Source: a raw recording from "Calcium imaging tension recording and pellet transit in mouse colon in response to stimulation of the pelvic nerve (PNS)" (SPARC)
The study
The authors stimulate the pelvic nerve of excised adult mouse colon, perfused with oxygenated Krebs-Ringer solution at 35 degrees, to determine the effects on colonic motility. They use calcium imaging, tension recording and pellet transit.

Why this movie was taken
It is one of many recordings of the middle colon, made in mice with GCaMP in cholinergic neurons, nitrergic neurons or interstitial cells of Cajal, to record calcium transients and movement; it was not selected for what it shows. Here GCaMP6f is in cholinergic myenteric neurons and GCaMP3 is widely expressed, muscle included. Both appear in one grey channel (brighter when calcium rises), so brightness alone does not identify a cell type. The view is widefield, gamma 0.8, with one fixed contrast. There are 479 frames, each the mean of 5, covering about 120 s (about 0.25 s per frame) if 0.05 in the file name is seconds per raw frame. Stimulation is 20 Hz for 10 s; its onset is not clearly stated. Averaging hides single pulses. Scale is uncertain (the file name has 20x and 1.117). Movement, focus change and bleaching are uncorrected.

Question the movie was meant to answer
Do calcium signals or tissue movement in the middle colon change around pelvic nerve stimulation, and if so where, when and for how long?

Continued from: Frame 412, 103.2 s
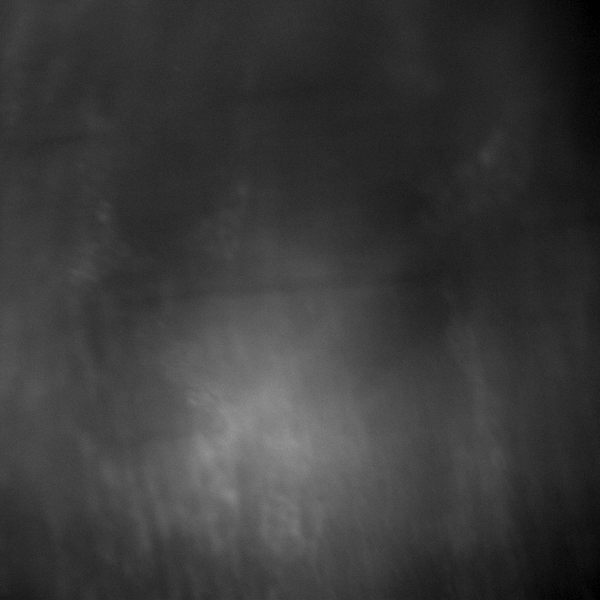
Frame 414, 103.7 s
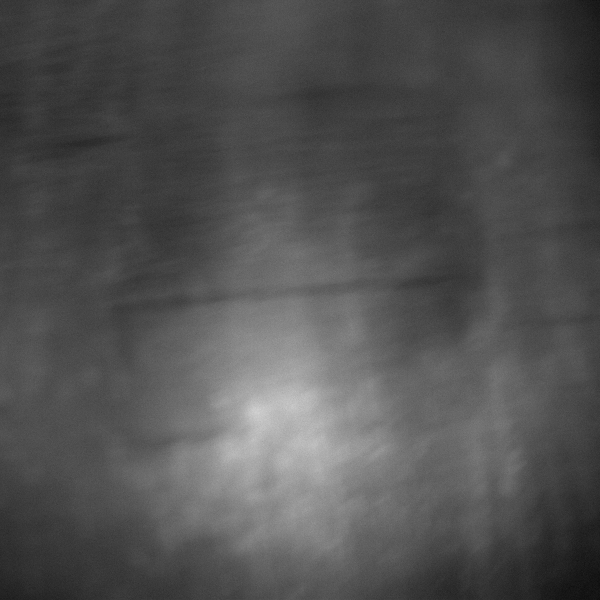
The muscle layers are recruited far more widely than in a normal wave, and the wall reverses its long leftward haul. Within half a second the signal rises across the whole field, including the right-hand tissue that usually lags. It is the largest in a train of pulses about a second apart, so it is more like repeated excitatory bursts than a sweeping pacemaker band. Defocus alone would not brighten so much tissue, so muscle calcium is probably rising, although tissue moving within the focal depth may add to it.

Fine striations and dark creases sharpen perpendicular to the circular fibres, which themselves blur. Longitudinal muscle is therefore probably in focus and perhaps active. Ganglia jump rightward by about a twentieth of the field on the left but less on the upper right, hinting at slight longitudinal shortening.

The haul and pulsing resemble the strong contraction from 32 s on a smaller scale, so this may be a second motor complex. Similar late pulsing appears at other times in two of three sibling recordings and not in the third, which favours a spontaneous event. Neurons fade into the glowing muscle rather than flare, leaving the trigger unidentified.

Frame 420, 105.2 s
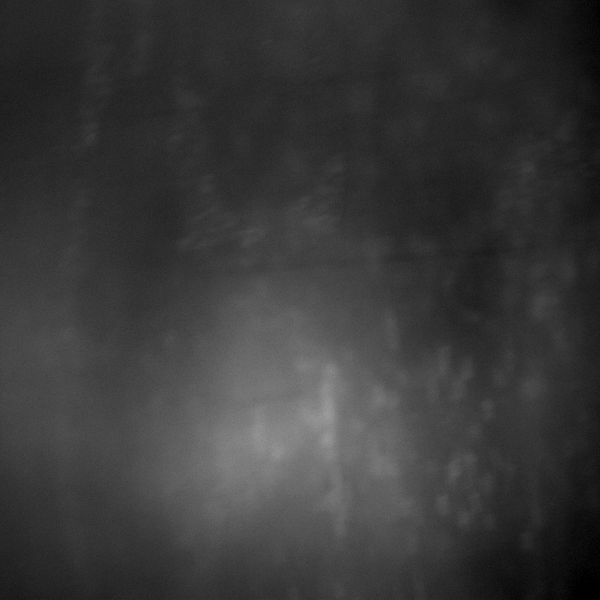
The wall's brief, widespread activation is already subsiding, and the tissue slides rightward along the colon. The signal falls across nearly the whole field within about a second, so muscle calcium is probably dropping. Focus shifts at the same time: longitudinal striations fade, short elongated cells stand out in the lower middle and right around 104.2 to 104.4 s, then fade, and by 105.2 s clusters of rounded, probably neuronal cells are clearest. The elongated cells could be briefly active muscle or interstitial cells, but the focal plane passing through the layers explains them equally well.

Ganglia and a bright strand along the circular axis travel about a tenth of the field, keeping their spacing fairly well. A rightward return after a leftward haul recalls 36 to 40 s, as expected if a longitudinal pull is released. Here, however, the muscle does not go on to a sustained contraction, and no ganglia light up as they did then. The strand shows no distinct calcium flare.

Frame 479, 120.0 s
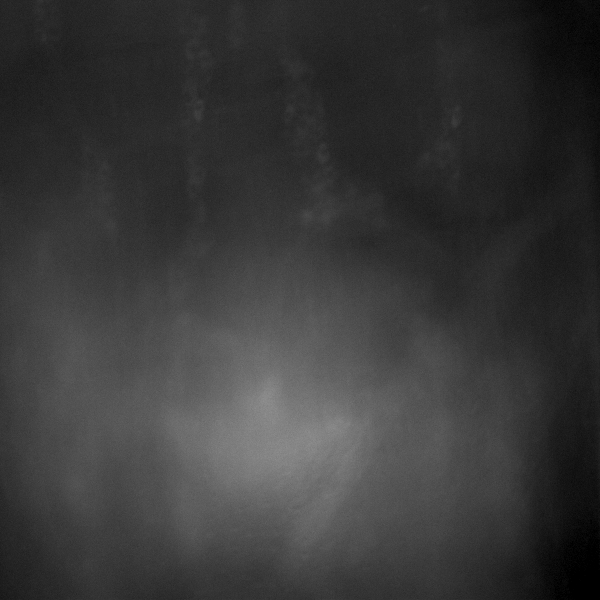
The muscle returns to its pacemaker-like rhythm after the wall finishes its rightward slide. Ganglia move almost a fifth of the field, nearly all by 107.7 s, then hold roughly in place with small rocking along the fibres. With the wall this still, calcium waves stand out. Many slender cells light up in the middle and right at 110.2 s and are almost all dark by 112.5 s. The next wave engages the left and lower middle at 115.0 s, reaches the right by 117.5 s and is gone by 120.0 s, about 7 s later and in the usual direction.

Neurons stay resolvable nearby, so these flashes are probably real calcium rises. Some active cells look angular or branched, so interstitial cells may be firing with muscle.

Ganglia lie close to where they started and are faint again, though sharp enough to show single cells, so the neuronal brightening near 36 to 52 s was a transient response. One ring-shaped neuron dims slightly after 112.5 s, but focus and overlying muscle could explain that. The rhythm outlasts both strong events. The first is probably the pelvic nerve response, from its neuronal activation and its timing shared with sibling recordings; the second may be spontaneous.

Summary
The middle colon moves its contents by combining rhythmic muscle activity with commands from myenteric neurons. At rest, sheets of probable circular muscle carried calcium waves along the colon, left to right, about every 6 to 7 s, consistent with pacing by interstitial cells, and ganglia rocked along the fibres with them.

From about 32 s one long, strong motor response replaced this rhythm. The sixth wave was unusually dense at 31.6 s, and the wall was hauled leftward by about a third of the field by 35.5 s, then swung rightward until about 42.5 s. Neurons across the ganglia brightened by 36 to 37 s, peaked at about 42 s and faded by about 56 s. Muscle signal rose in two phases, to about 38.5 s and again from 41.5 s, reaching twice its resting level at 49 s. Ganglia drew together along the fibres by about 8% and stayed there, so circular muscle shortened and held. The glow pulsed across the whole field every 0.75 to 1.4 s. The pulses slowed and faded by about 69 s, as ganglia moved apart again by about a tenth.

Ordinary waves returned by 78 s. A smaller event at about 95.5 to 105 s pulled the wall leftward in jerks and ended in a field-wide flash at 103.7 s. By 110 s the resting rhythm was back, and by 120 s the same ganglia lay near their starting positions.

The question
Yes, calcium signals and movement change strongly, and the change is probably a response to the pelvic nerve. It begins near 32 s and involves neurons in nearly every ganglion (visible from 36 to about 56 s), muscle across the field (to about 69 s) and movement of the whole wall. The neuronal rise is separable from focus and muscle glow: the same ganglion stood nearly three times as far above its surroundings at 41.2 s as at 30.6 s, when the local glow was near rest and the cells were less sharp. Three sibling recordings with the same mice and stimulus show the same haul, neuronal brightening and long pulsing contraction, starting within about 5 s of the same time, which chance would not readily produce. Two limits remain: stimulus onset is not marked, so delay cannot be measured, and no unstimulated recording was available. Waves before 31 s and the event near 100 s need no nerve stimulus; late events in the siblings come at different times or not at all.

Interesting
1. Fast pulses ride on the long contraction, in step across the field, and slow from about 0.75 to 1.4 s apart as it ends. In other work, most myenteric neurons fire together at about 2 Hz during colonic motor complexes and drive muscle at the same rate (PMC7418536). Confidence is high that the pulses occur, low for their true rate, since four frames a second could alias faster firing, and moderate for neural drive. Imaging at 20 frames or more per second before and after hexamethonium would test it.

2. Neurons are brightest at 39 to 42 s, when muscle signal briefly falls nearly to rest before the main circular contraction. Neurons may first drive longitudinal muscle, seen as the haul, with a spell of inhibition before circular excitation. Confidence is high for the neuronal rise, moderate for the pause and low for the cause, since focus moves between layers. Layer-resolved imaging with a calcium-insensitive reference, with and without nitric oxide synthase block, would help.

3. Thin or branched cells light up with the resting waves (19.1 and 110.2 s), perhaps interstitial cells firing alongside muscle. In a recording with GCaMP only in Kit-positive cells, rows of slender cells also fire rhythmically along the circular axis, about every 4 s, close to the 15 per minute reported for submucosal interstitial cells (PMC7806270) and faster than here. Confidence is low to moderate, as shape and rhythm are the only evidence. Kit staining of the same field would identify them, and ANO1 block would test pacing.

